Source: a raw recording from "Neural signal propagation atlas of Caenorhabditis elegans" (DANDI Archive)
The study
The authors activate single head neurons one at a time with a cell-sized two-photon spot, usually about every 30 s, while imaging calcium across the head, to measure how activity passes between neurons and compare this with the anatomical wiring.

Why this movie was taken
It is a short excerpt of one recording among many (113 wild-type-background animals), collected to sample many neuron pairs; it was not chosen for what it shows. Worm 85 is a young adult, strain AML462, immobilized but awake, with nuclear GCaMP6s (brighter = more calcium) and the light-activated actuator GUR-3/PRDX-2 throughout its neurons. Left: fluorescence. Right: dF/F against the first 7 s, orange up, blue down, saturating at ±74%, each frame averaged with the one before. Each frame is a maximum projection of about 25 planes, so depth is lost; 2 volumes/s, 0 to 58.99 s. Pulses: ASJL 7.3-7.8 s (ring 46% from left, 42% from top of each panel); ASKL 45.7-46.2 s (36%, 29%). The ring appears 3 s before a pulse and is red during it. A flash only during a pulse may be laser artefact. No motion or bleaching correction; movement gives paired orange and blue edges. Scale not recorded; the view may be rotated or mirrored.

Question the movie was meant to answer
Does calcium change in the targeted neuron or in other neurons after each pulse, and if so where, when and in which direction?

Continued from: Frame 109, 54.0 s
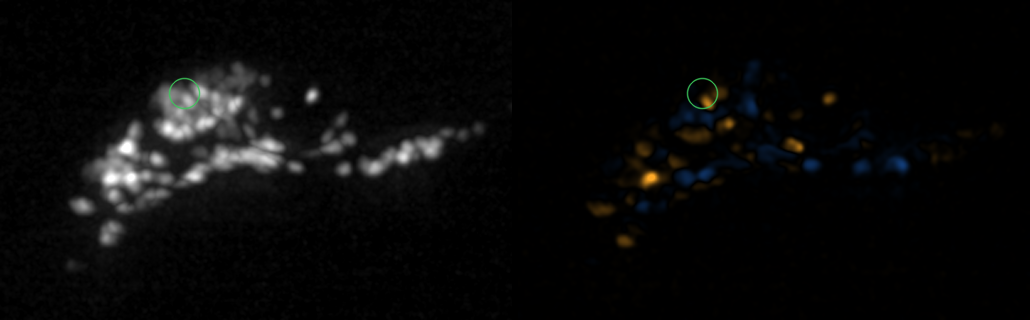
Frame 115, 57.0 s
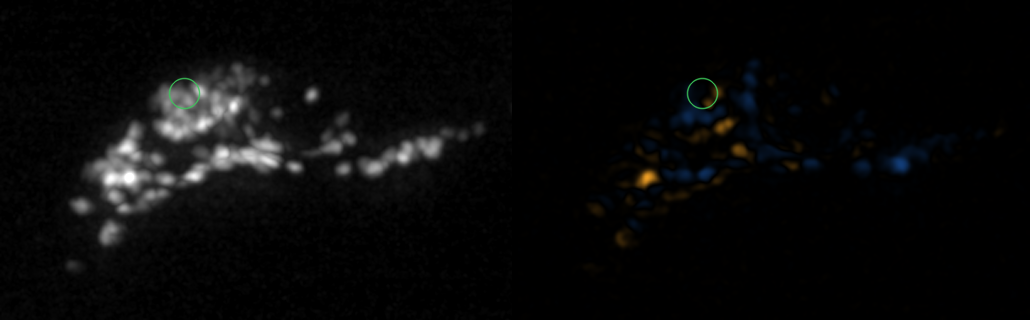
ASKL is returning toward rest. Its calcium falls from about 85% above baseline at 54.0 s to about 40% at 57.0 s, passing half its peak rise near 56 s, about 10 s after the pulse. The smooth fall fits calcium being cleared after a GUR-3/PRDX-2 response, on a time course similar to ASJL's. The nucleus at its posterior edge does not fall with it and remains about 30% up, so its activity is separate.

The anterior ventral nucleus stays high, at roughly 65 to 80%, with a brief dip at 55.5 s that is within sampling flicker; a rise lasting about 6 s favours real calcium activity, still without proof that ASKL caused it. The dorsal nucleus of the posterior ventral row has started to decline, to about 40%. The small nucleus anterior and ventral to ASJL remains about 40% up after its earlier, larger rise, so its persistence does not point to ASKL.

The anterior neighbour of the brightest nucleus is back near baseline, and the middle ventral-edge nucleus has faded to about 25%, the posterior one to 45%. Both ventral-chain nuclei are still about 30 to 45% below baseline.

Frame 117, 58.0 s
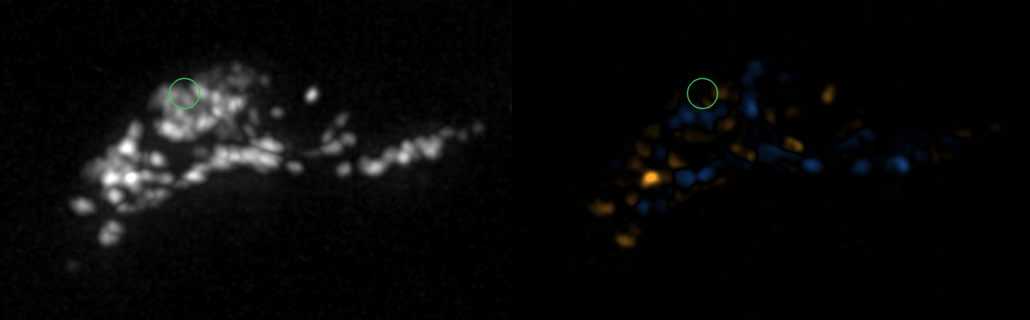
ASKL continues to recover, and its nucleus is about 25 to 30% above baseline by 58.0 s, about 12 s after the pulse, as calcium is cleared. The nucleus at its posterior edge stays about 27% up, so the signal at the target's edge belongs at least partly to this second neuron rather than to a remnant of ASKL.

The anterior ventral nucleus remains about 75% up. About 7 s of elevation favours real calcium activity; its latest apparent peak is within sampling flicker, and one trial cannot link it to ASKL. The dorsal nucleus of the posterior ventral row is still raised by about 45%.

The posterior ventral-edge nucleus of the dense cluster looks weaker in this sweep, but beneath the flicker it is declining gradually, to about 35%, along with the middle one at about 20%. The anterior neighbour of the brightest nucleus has fully returned to baseline, completing the mirror-image change that began at about 16 s. The small nucleus anterior and ventral to ASJL is still about 45% up. Both ventral-chain nuclei remain low, so that change has outlasted the one in the dense cluster.

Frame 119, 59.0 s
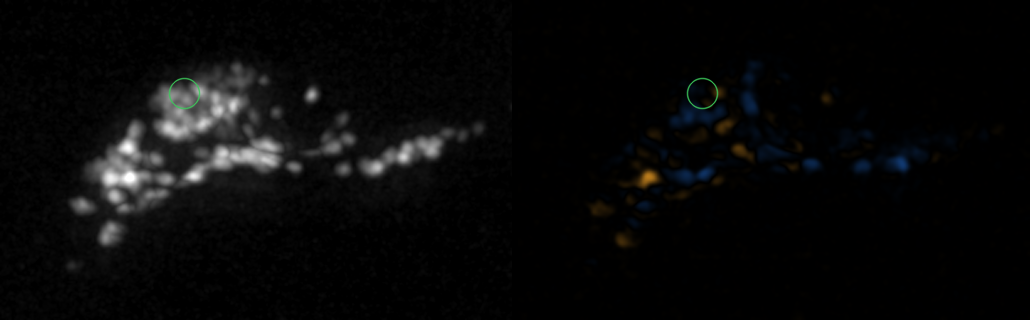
ASKL has nearly returned to rest by 59.0 s, about 13 s after its pulse: its nucleus is still about 20% above baseline and falling. The nucleus at its posterior edge remains about 25% up, a small sustained rise that began within about a second of the pulse. It could have been activated directly by the spot or be coupled to ASKL.

The anterior ventral nucleus stays about 70% up and the dorsal nucleus of the posterior ventral row about 35 to 40% up. The isolated posterior nucleus is also modestly raised, by about 20%. Fast dimming and recovery among these nuclei are depth-sampling flicker on top of slower calcium. The ventral-edge nuclei of the dense cluster continue their decline, while the two ventral-chain nuclei and several ventral-row nuclei remain about 35 to 45% low.

Overall, both targets responded: ASJL almost fourfold and ASKL about twofold, each with a delayed rise and slow recovery. One narrow nucleus beside ASJL and at least three nuclei after the ASKL pulse changed soon enough to be candidate followers. Single trials in a spontaneously active network cannot show that either target caused these changes.

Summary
*C. elegans* head neurons communicate through synapses, gap junctions and neuropeptides; here GUR-3/PRDX-2 should depolarize one sensory neuron at a time while nuclear GCaMP6s reports calcium. Before the first pulse the network was quiet except for a weak opposing pair in the dense cluster. After the ASJL pulse (7.3-7.8 s), ASJL's calcium rose steeply from 9.0 s, held almost fourfold its resting signal from 11 to 15.5 s, halved by 20 s and was near baseline by 33-36 s. A narrow nucleus beside it rose from 11-13 s, peaked near 19.5 s (+70%) and faded over about 25 s. From about 15-19 s the wider network shifted: two ventral-chain nuclei fell by 45-50% and stayed low, one dense-cluster nucleus fell by 55% and recovered, and its ventral-edge neighbours rose, the middle one doubling by 37 s before declining. Ventral-row nuclei dimmed from 24 s. After the ASKL pulse (45.7-46.2 s), ASKL roughly doubled by 49.5 s, halved by 56 s and was about 20% up at 59.0 s. An adjacent nucleus, a dorsal nucleus of the posterior ventral row and an anterior ventral nucleus also rose. The fast flicker came from uneven depth sampling; the head hardly moved.

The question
The movie answers this partly. Both targets increased: ASJL strongly (10.5-18 s frames, back to baseline at 36.5 s) and ASKL clearly (47.5-57 s frames). Other neurons changed too. Candidates to follow ASJL are the narrow adjacent nucleus (up, about 3.5-5 s after the pulse, 13-27.5 s) and, less convincingly, the ventral-chain decrease from about 15 s. Candidates to follow ASKL are the nucleus at its posterior edge (up within about 1 s, through 59.0 s), the dorsal posterior-row nucleus (up from about 48 s, peak 54 s) and the anterior ventral nucleus (sustained from 51 s, on an earlier slow rise). In-plane drift of a few percent of a nuclear width is too small to produce them. With one trial per target and ongoing activity, neither transmission nor its absence is shown.

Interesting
1. The anterior neighbour of the brightest nucleus and the middle ventral-edge nucleus mirrored each other throughout, even before any pulse (correlation about -0.9). They may belong to opposing network states; in other immobilized worms, forward-active and reverse-active neurons are negatively correlated, and the signal reaches the ventral cord (PMC7014571). I am confident of the opposition, unsure of the identities. NeuroPAL labels and long recordings without stimulation would test this.

2. Both targets rose 1-2 s after the pulse and decayed over about 10 s, but ASJL's relative rise was about three times larger. Actuator level, laser aim (ASKL's nucleus lay off the centre of the aim), resting brightness or excitability could differ. I am confident of the timing; the cause is a guess. Repeated pulses at graded power, with cytoplasmic calcium or voltage imaging, would separate these.

3. The nuclei that rose beside each target could be followers or neurons caught directly by the spot; the more distant rises after ASKL could be synaptic, peptidergic or spontaneous. I am fairly sure of the activity and very unsure of its cause. Repeated pulses, mock pulses aimed beside the target, and *unc-31* mutants with impaired dense-core vesicle release would test it.

